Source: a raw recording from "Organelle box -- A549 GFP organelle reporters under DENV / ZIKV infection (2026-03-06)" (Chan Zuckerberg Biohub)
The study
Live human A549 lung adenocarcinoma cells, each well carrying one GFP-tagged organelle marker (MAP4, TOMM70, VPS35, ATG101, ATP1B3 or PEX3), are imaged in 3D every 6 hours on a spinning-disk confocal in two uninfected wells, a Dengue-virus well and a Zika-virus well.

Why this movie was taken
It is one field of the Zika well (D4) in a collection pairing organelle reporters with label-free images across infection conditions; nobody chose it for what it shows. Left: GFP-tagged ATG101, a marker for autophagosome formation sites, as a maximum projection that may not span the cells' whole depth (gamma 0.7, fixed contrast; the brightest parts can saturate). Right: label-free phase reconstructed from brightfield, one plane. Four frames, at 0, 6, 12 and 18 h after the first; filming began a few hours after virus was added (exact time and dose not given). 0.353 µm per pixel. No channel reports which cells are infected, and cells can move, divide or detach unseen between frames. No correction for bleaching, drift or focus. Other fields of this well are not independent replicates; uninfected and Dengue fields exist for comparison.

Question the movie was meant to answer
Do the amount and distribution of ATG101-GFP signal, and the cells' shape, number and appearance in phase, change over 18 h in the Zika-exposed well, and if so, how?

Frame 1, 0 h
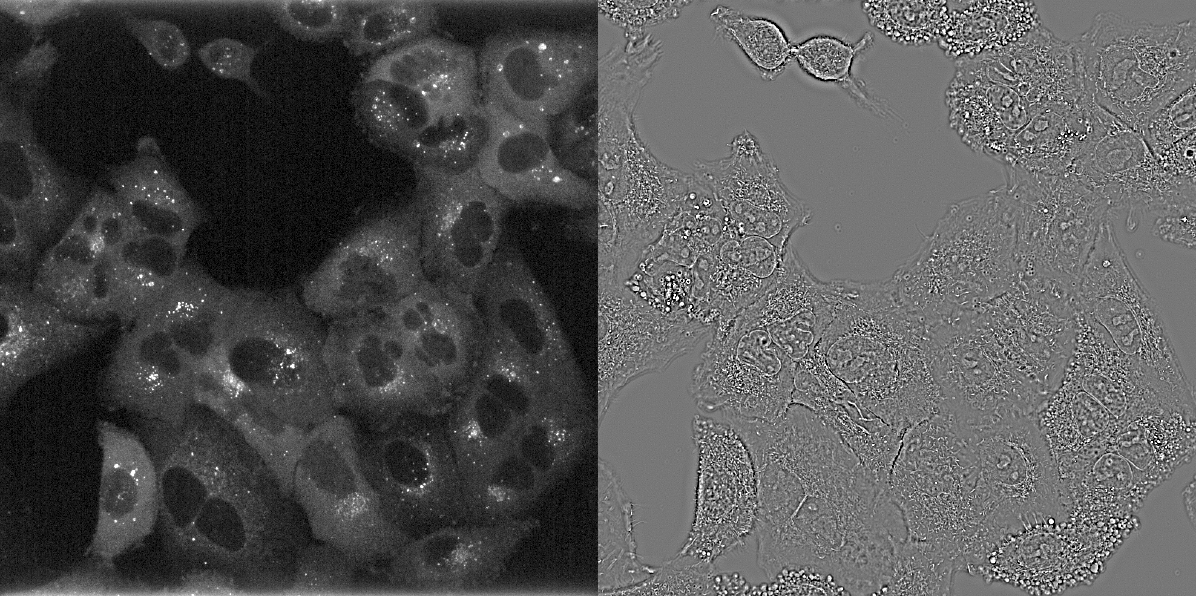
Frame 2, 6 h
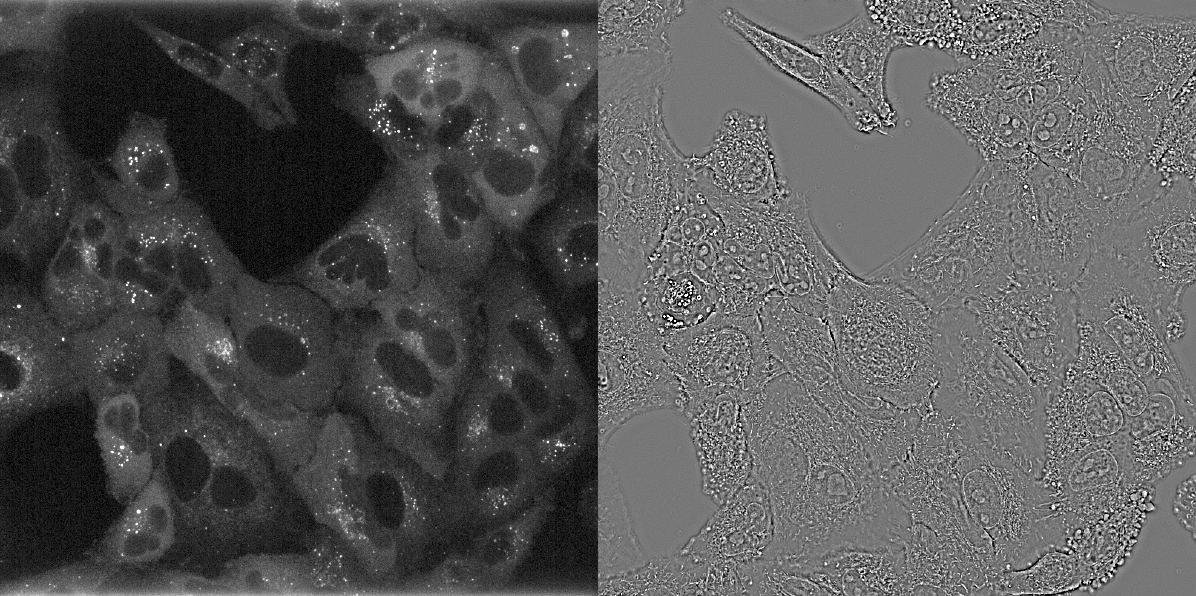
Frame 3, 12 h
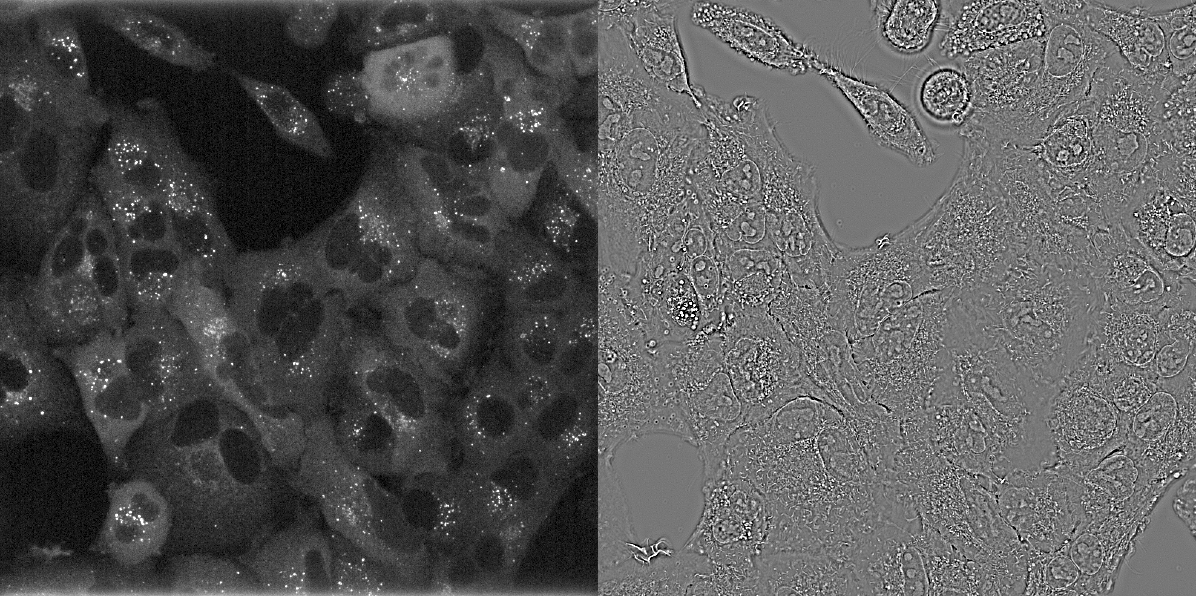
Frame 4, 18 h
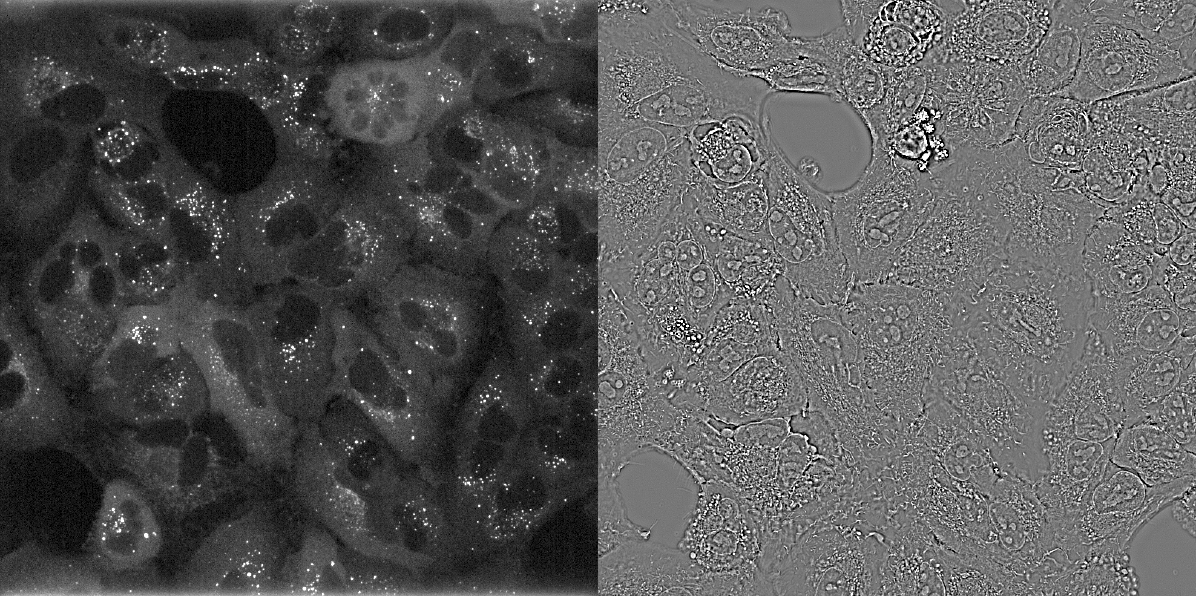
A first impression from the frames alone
ATG101 puncta accumulate in the Zika well while puncta thin out in crowding uninfected fields. Earlier measurements gave about 30, 28, 32 and 35 puncta per 1,000 µm² of cell at 0, 6, 12 and 18 h. Three uninfected fields also became crowded but lost 11–22% of their puncta density, whereas a second field of this Zika well and one dengue field rose 13–15%. Two flaviviruses moving the same way suggests (inference) a shared response such as ER stress raising ULK1-complex recruitment, or slower clearance of its sites. There is one Zika well and infected cells are unmarked, so a well effect remains possible.

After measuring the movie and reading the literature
Bright autophagy dots rise; viral cause unproven
Over 18 hours bright ATG101 dots became denser on the cell sheet in three of three virus-exposed fields but clearly so in only one of three uninfected fields; the sheets also crowded, and dots per cell do not reliably separate the groups, so a viral cause is unproven.

What is missing comes first: there is one well per virus, no marker of infected cells, and nothing here measures ER stress, autophagic flux or clearance. The cause is therefore untested.

ATG101 belongs to the ULK1 complex, which gathers where autophagosomes begin (established knowledge). The first reader proposed that these sites accumulate in Zika- and dengue-exposed cells while thinning in uninfected ones.

The rise is real as a density. In the main movie bright puncta go from 11.9 to 20.1 per 1,000 µm² after noise correction. Injected spots are recovered equally at both times and the rise survives added blur. All 3 of 3 virus-exposed fields rise at t50 (x1.36 to 1.45), against 1 of 3 uninfected fields (0.89, 1.17, 0.95). Measured as contrast to local cytosol the gap is clearest: 1.44-1.66 against 0.86-1.06.

Three things weaken the claim. First, thinning in controls is partly camera noise: raw losses of 23, 7 and 16% shrink to 12, 2 and 7%. Second, for the brightest puncta one uninfected field, un2_5, rises x1.40, as much as ZIKV_8 and DENV_4, while its sister field in the same well does not change (1.01). Third, cells crowd. In the main movie cell area grew 17% while my eye count rose from 29 to 44 cells. Per cell, t30 counts are 0.91, 0.97 and 1.04 in infected fields and 0.80, 0.94 and 1.02 in controls.

Evidence against my cautious reading: per-cell ratios are higher in all three infected fields at t50 (1.12-1.17 against 0.80-1.12, nearly tied) and at contrast >0.5 (1.23-1.29 against 0.77-1.11). But with a 12% counting error the infected/uninfected ratio is 1.17 [0.84-1.63] and 1.32 [0.96-1.83], and these intervals omit well-to-well variation.

A maximum projection could add to the effect if crowded cells are thicker, since more puncta then fall on each unit of area; only the stack could test this. Fixed contrast clips the brightest spots but does not create them.

The record has no paper. The nearest paper opened, PMC5977252, shows LC3 dots rising in Zika-infected endothelial cells; what would be new is the ULK1-complex step in live A549 cells for both viruses. Confluence is itself a published confounder of autophagy puncta.

Deciding experiment: ATG101 puncta per cell in NS3-positive and NS3-negative neighbours at matched density, in replicate wells, with bafilomycin.

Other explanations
1) Shared flavivirus effect on ATG101 site brightness or number (about 30%). For: both viruses same direction; the density gap survives noise correction and contrast normalisation; dengue autophagy depends on ER stress in PMC4823927 and PMC5765116 (abstracts only). Against: one well per virus; perfect separation of two against two wells is p = 1/6 one-sided; un2_5 ties at t80 and reaches 1.51 at contrast >0.8; per-cell intervals include 1; onset differs between the viruses.
2) Density-dependent loss of autophagy puncta in the filling controls (PMC6063886): about 15% as a major factor. For: un2_1 and un1_7 are flat or lower. Against: un2_5 rises while filling; the crowded main movie rises.
3) Focus or sharpness: about 10% as main cause. For: sharpening in all six movies. Against: blur and injected-spot tests.
4) Projection: crowded cells may be thicker, and a maximum projection lays more puncta onto each unit area; it may also miss depth. It could inflate density in any filling field and cannot be tested without the stack (contributor, about 40%).
5) Falling noise detections exaggerate the control decline (about 80% that it contributes); they do not explain the bright rise.
6) Medium ageing or nutrient depletion in dense wells: untestable, about 20% as contributor.
7) ER stress or slower clearance specifically: untested.

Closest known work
Nearest opened: PMC5977252 (passages read). Zika raises LC3-II and the fraction of HUVEC with LC3 dots, with p62 falling from 12 h. Same: autophagy dots, similar hours. Differs: LC3 not ATG101, endothelial cells, mock control and flux markers. Left as new, if real: a live rise at the ULK1-complex step, in A549, for both viruses.
PMC9667116 (passages read): Zika raises AMPK and ULK1 Ser-556 activity in Huh7. Same: ULK1 arm. Differs: no match for ATG101; no ATG101 puncta.
PMC6063886 (passages read): LC3 and ATG16L1 puncta fall at high confluence, and confluence is named as a confounder. Same: density and puncta. Differs: no virus, other cells.
PMC4823927, PMC5765116 (not opened): dengue autophagy needs ER stress. PMC7204160 (not opened): Zika raises LC3 puncta in RAW264.7 and BV2. Both differ in marker and cells.
No paper found on ATG101 puncta over time in Zika- or dengue-exposed A549.

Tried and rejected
DoG thresholds 10-20: about half noise. Negative-peak subtraction: biased, because bright puncta create negative surrounds. Automatic nuclear counts and nuclear-interior null: missed nuclei and caught gaps, so replaced by eye counts. Focus or lost sensitivity as sole cause: rejected. My own first reading, that per-cell values simply overlap, was too strong: they overlap at t30 and t80, but infected fields are higher at t50 (narrowly) and at both contrast thresholds, within count error. A sixth movie was refused.

